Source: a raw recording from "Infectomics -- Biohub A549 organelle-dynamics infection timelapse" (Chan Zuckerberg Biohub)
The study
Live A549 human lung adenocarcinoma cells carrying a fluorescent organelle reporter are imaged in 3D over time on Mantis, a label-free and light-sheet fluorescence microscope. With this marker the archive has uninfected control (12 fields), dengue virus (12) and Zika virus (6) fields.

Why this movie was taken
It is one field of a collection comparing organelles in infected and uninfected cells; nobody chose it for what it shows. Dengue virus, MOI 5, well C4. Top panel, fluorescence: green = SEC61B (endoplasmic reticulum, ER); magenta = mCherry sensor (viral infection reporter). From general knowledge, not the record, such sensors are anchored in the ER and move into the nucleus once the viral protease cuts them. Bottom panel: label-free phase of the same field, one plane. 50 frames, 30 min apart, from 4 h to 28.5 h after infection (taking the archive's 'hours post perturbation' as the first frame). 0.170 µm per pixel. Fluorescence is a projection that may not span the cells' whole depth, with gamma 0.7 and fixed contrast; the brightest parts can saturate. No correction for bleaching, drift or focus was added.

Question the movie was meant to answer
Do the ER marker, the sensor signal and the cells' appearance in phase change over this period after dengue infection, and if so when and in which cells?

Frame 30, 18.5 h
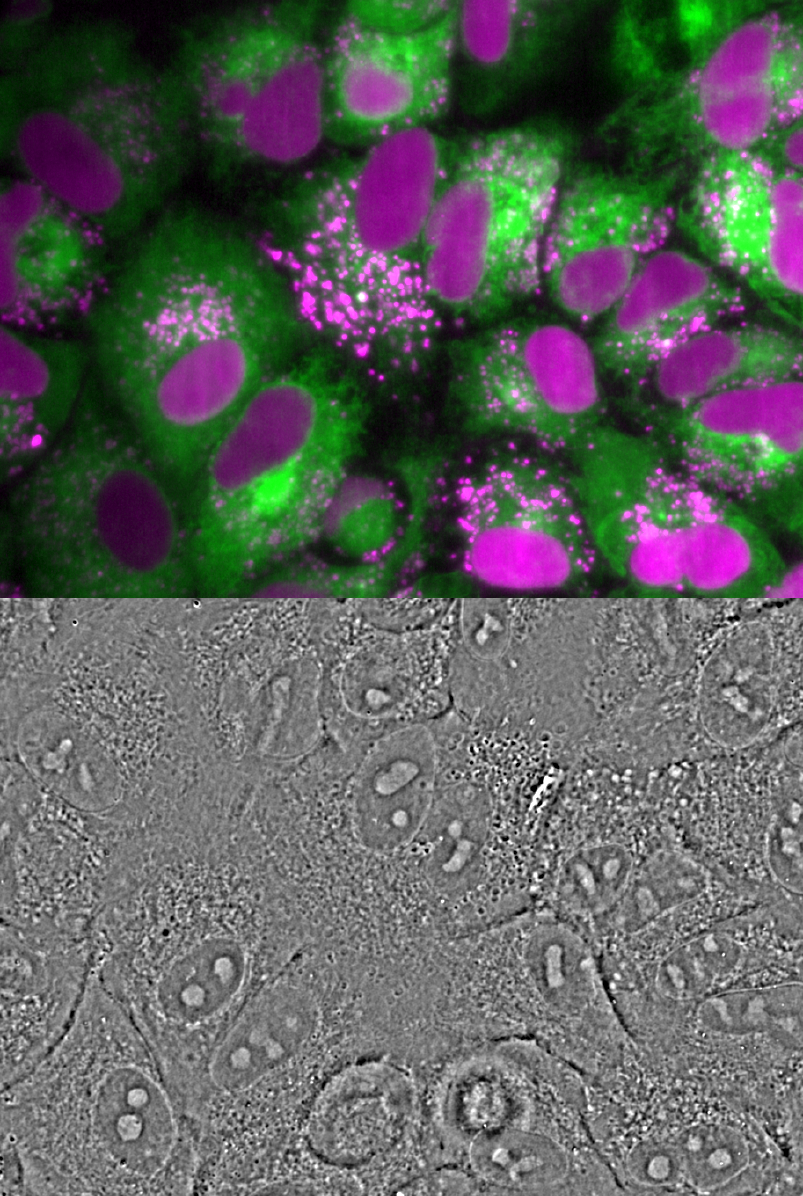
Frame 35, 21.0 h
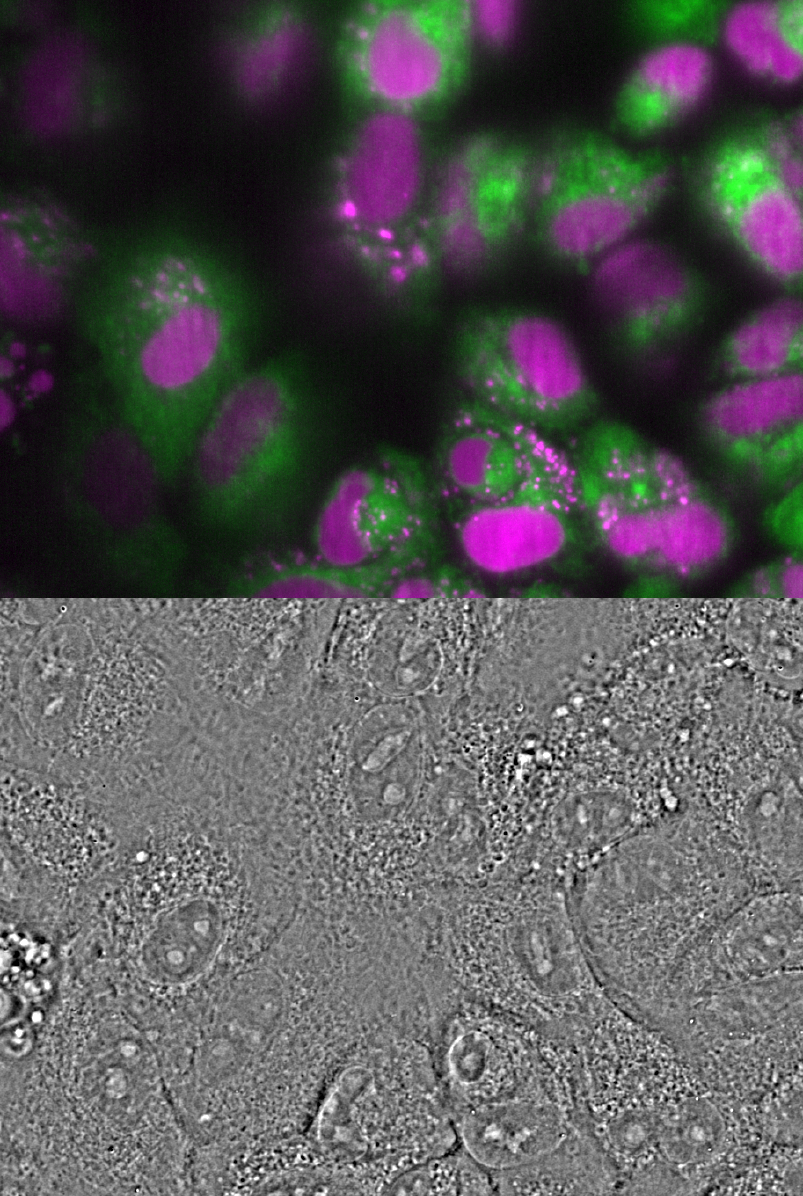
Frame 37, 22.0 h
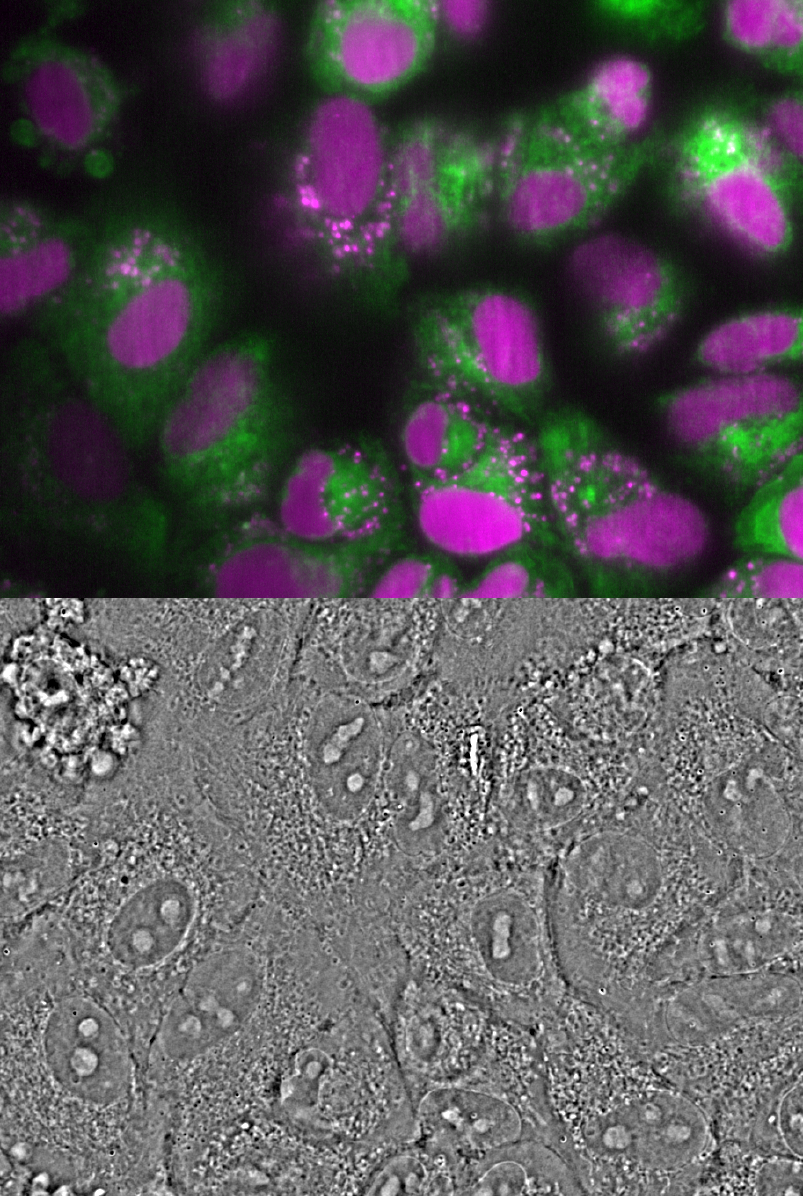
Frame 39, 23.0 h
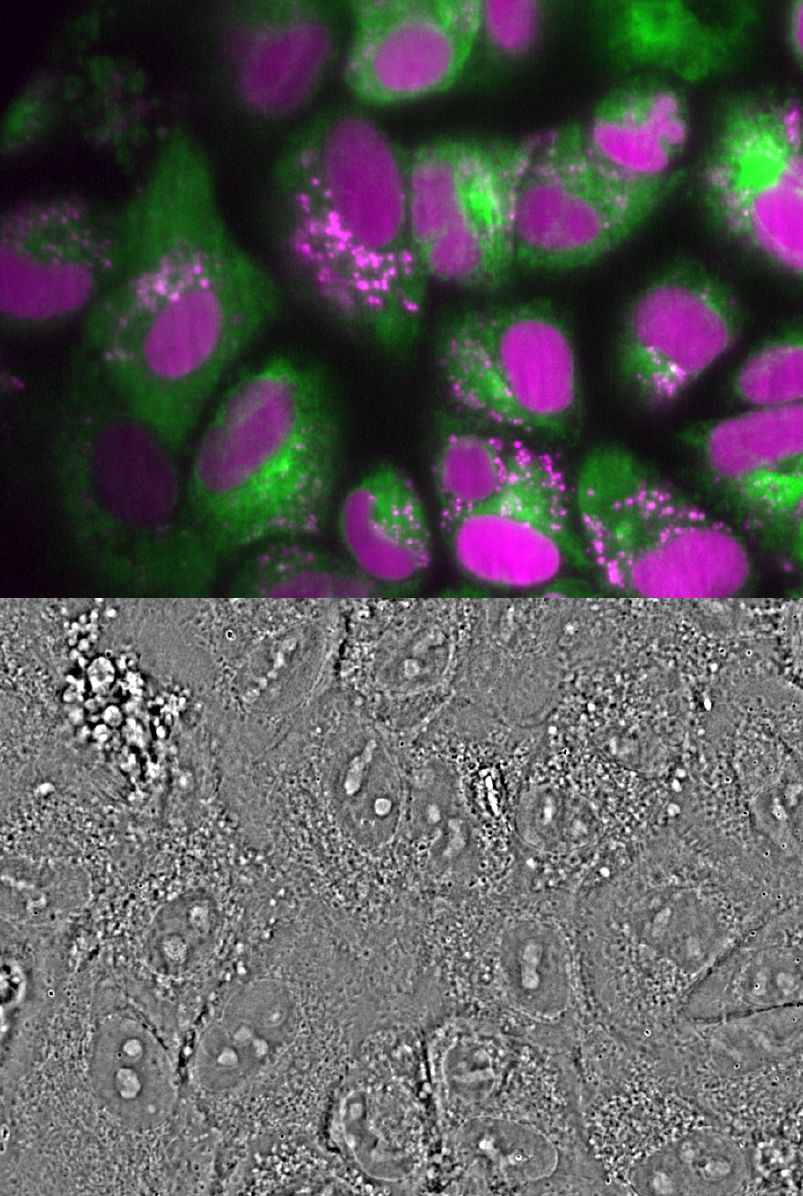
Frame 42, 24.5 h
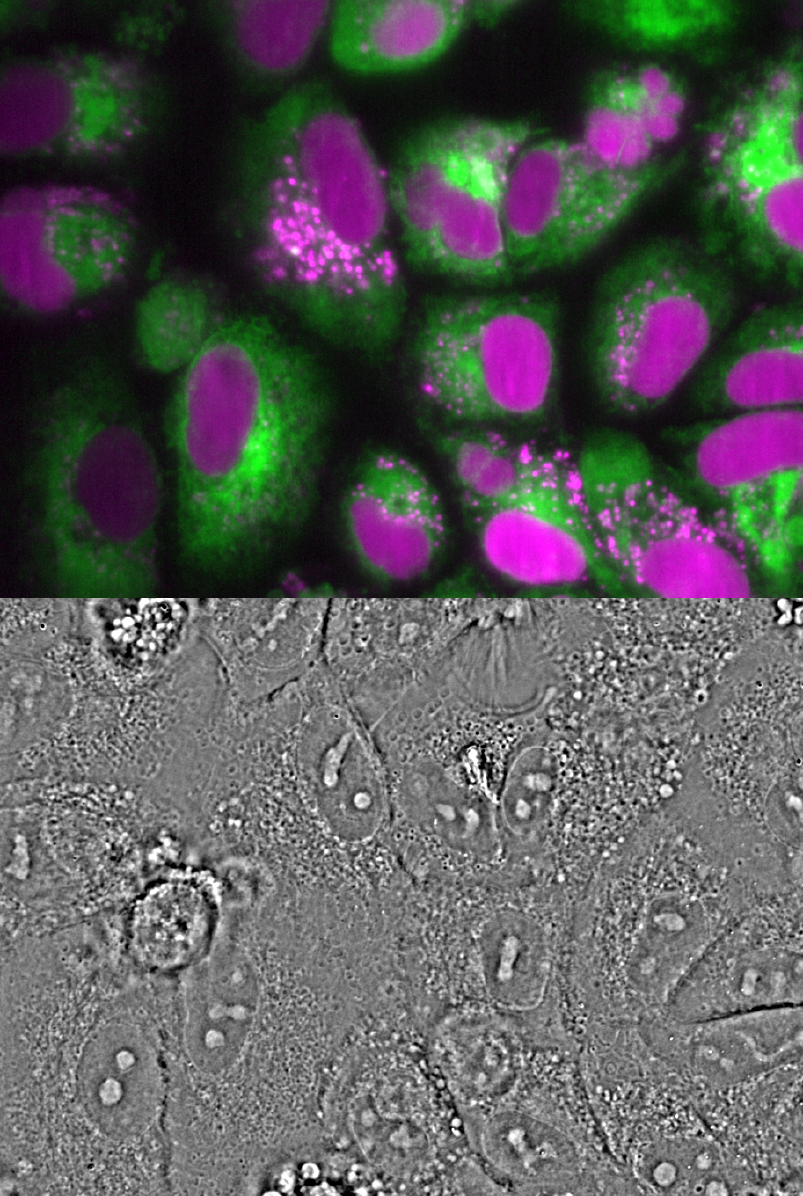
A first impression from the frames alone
Possible cell-in-cell event: a round daughter sits inside or on an infected neighbour, loses its nuclear sensor, and the presumed host later blebs. Seen: after division, one daughter stays as a round, ringed body in phase for hours. By 18.5-20 h its position overlaps the puncta-rich cytoplasm of the bright-nucleus neighbour rather than free space. From 20 to 23 h it is a small round unit, half mCherry nucleus and half SEC61B mass, with a dark rim. The neighbour's puncta curve around it, and the neighbour's nucleus lies to one side. The inner nuclear mCherry fades between 24 and 25 h while a ringed body remains in phase. The outer cell's ER turns into a coarse mesh at 27 h and it blebs by 28.5 h. Established: weak adhesion at mitosis can drive entosis in other epithelial cells, and engulfed cells often die inside the host vacuole. Inference: the notes call this a poorly respreading daughter, but engulfment explains its persistent roundness, dark rim and encircling puncta together. If real, it is a route by which infected cell contents could enter a neighbour. A daughter simply lying on top of its neighbour is the main alternative.

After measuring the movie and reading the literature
Newborn cell sits in pocket of neighbouring cell
In one event in a dengue-exposed culture, a newly divided cell sat for about four to five hours ringed by its neighbour, probably in a pocket on that cell, then vanished from the imaged layer; whether it was ever fully enclosed cannot be told from these images.

What cannot be tested comes first. To call this cell-in-cell needs host material above and below the small cell, and these data are a projection plus one phase plane. There is one event, in one of six movies viewed.

A sensor-positive cell in a dengue-exposed A549 field divides at 17-17.5 h. One daughter re-spreads; the other stays round against a neighbour with a bright nuclear sensor. At 18.5-19 h its body overlaps the neighbour in phase, yet the neighbour's ER is continuous there in fluorescence. The inference is that it lay outside the slab, probably on top. A small nucleus then appears in the slab, and at 21-22.5 h a small whole cell sits in a dark ring with neighbour ER and puncta curving round it.

The ring is more than ordinary nuclei give: scored the same way, 165 other sites in six movies reach at most 0.10, the event 0.22 and 0.19 in two frames. It is marginal at 22.5 h and not distinct at 22 h or in the other frames. A second measure, the share of directions with a gap, did not separate the event from ordinary sites, so I do not use it to say how complete the ring is.

The first reader's ending needs correcting. The inner nucleus is bright at 24.5 h and nearly gone by 25-25.5 h, while the neighbour's nucleus and the field stay steady. ER fills its place, and later a blurred ringed body overlies the neighbour's sharp nucleus. Leaving the slab explains this best. Against that, the nucleus looks smaller and two-lobed at 24.5 h, so death and expulsion remain possible, and the later body could be another cell. A numerical test of phase blur was uninformative.

Could projection produce it? In part. The slab rises just when the ring is clearest, which exaggerates the descent, and stacking could make a cell lying in a dent look enclosed. Stacking alone explains the displaced puncta less well.

I favour an unsealed pocket (about 55%) over a closed, reversible cell-in-cell (about 25%). The neighbour blebs at 28.5 h, but so do many cells without a visible guest; cause, and any role of dengue, are untested. Transfer of contents is unsupported: the neighbour's nucleus was already sensor-positive before contact.

The nearest paper opened, PMC5505699, describes daughters entering adherent neighbours after mitosis in other epithelial lines, with closure shown. Only the setting and an apparent exit are left as new. The record has no paper. Z-sections at 20-24 h would decide.

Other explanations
1. Closed transient cell-in-cell (mitotic entosis) with release, about 25%. For: entry soon after mitosis, strong ring in two frames, displaced puncta. Against: continuous ER at the site before and after; no roof shown.
2. Inner cell dies in or on the neighbour at about 24.5-25 h and its remains are lost or expelled, about 12%. For: two-lobed shrinking nucleus, granular phase. Against: no mCherry fragments seen in the slab; sensor lost in one to two frames; hole refilled.
3. Only overlap or lateral contact, with slab shift and projection making the ring, about 8%. For: the slab does rise in frames 35-38, the very frames with the ring. Against: the ring stands out from 165 ordinary sites, 25 of them in frames 36 and 38 of this movie; puncta are displaced.
The neighbour's death at 28.5 h: cause cannot be told. Many cells without a visible guest bleb in the dengue fields.

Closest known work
Nearest, PMC5505699 (opened at passages): mitotic entosis in adherent 16HBE, MCF7 and HCT116; one or both daughters enter an adherent neighbour during or shortly after mitosis; most inner cells die. Same: timing, one daughter, adherent host, ringed round cell. Differs: no virus, other lines, closure shown by confocal and electron microscopy. Left as new: only the setting (A549, dengue-exposed) and an apparent exit, in one event without proof of closure.
PMC7563411 (not opened, abstract): internalised cells can stay alive and leave the host. Same: exit. Differs: review on cancer.
PMC6695441 (opened at passages): normal tissue lines, including lung BEAS-2B, engulf mostly necrotic cells. Differs: dead prey, no mitosis.
PMC9640912 (opened at passages): live ER and protease-reporter imaging in dengue; passages seen do not describe cell-in-cell events.
Of eight searches, four joined virus with cell-in-cell or engulfment and two named A549 (36 also did); no title or opening shown described this. Titles and abstracts only, so absence is not proved.

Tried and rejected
Angular completeness of the ring: failed its null, withdrawn. Phase-blur ratio: does not separate in-slab from out-of-slab frames, withdrawn. Nucleus segmentation over the crop merged neighbours; only field medians used. Second possible case in the main movie (frames 41-46): two cells side by side, separating. B2 site with the highest null score: ordinary nucleus. Divisions in field C_4_002000 and in two controls: daughters beside or slightly overlapping neighbours, no ring seen. Left sister's crescent nucleus round an ER mass: a re-spreading cell like control daughters, so that shape alone is not evidence. Bleaching or field-wide focus loss for the vanished nucleus: rejected.

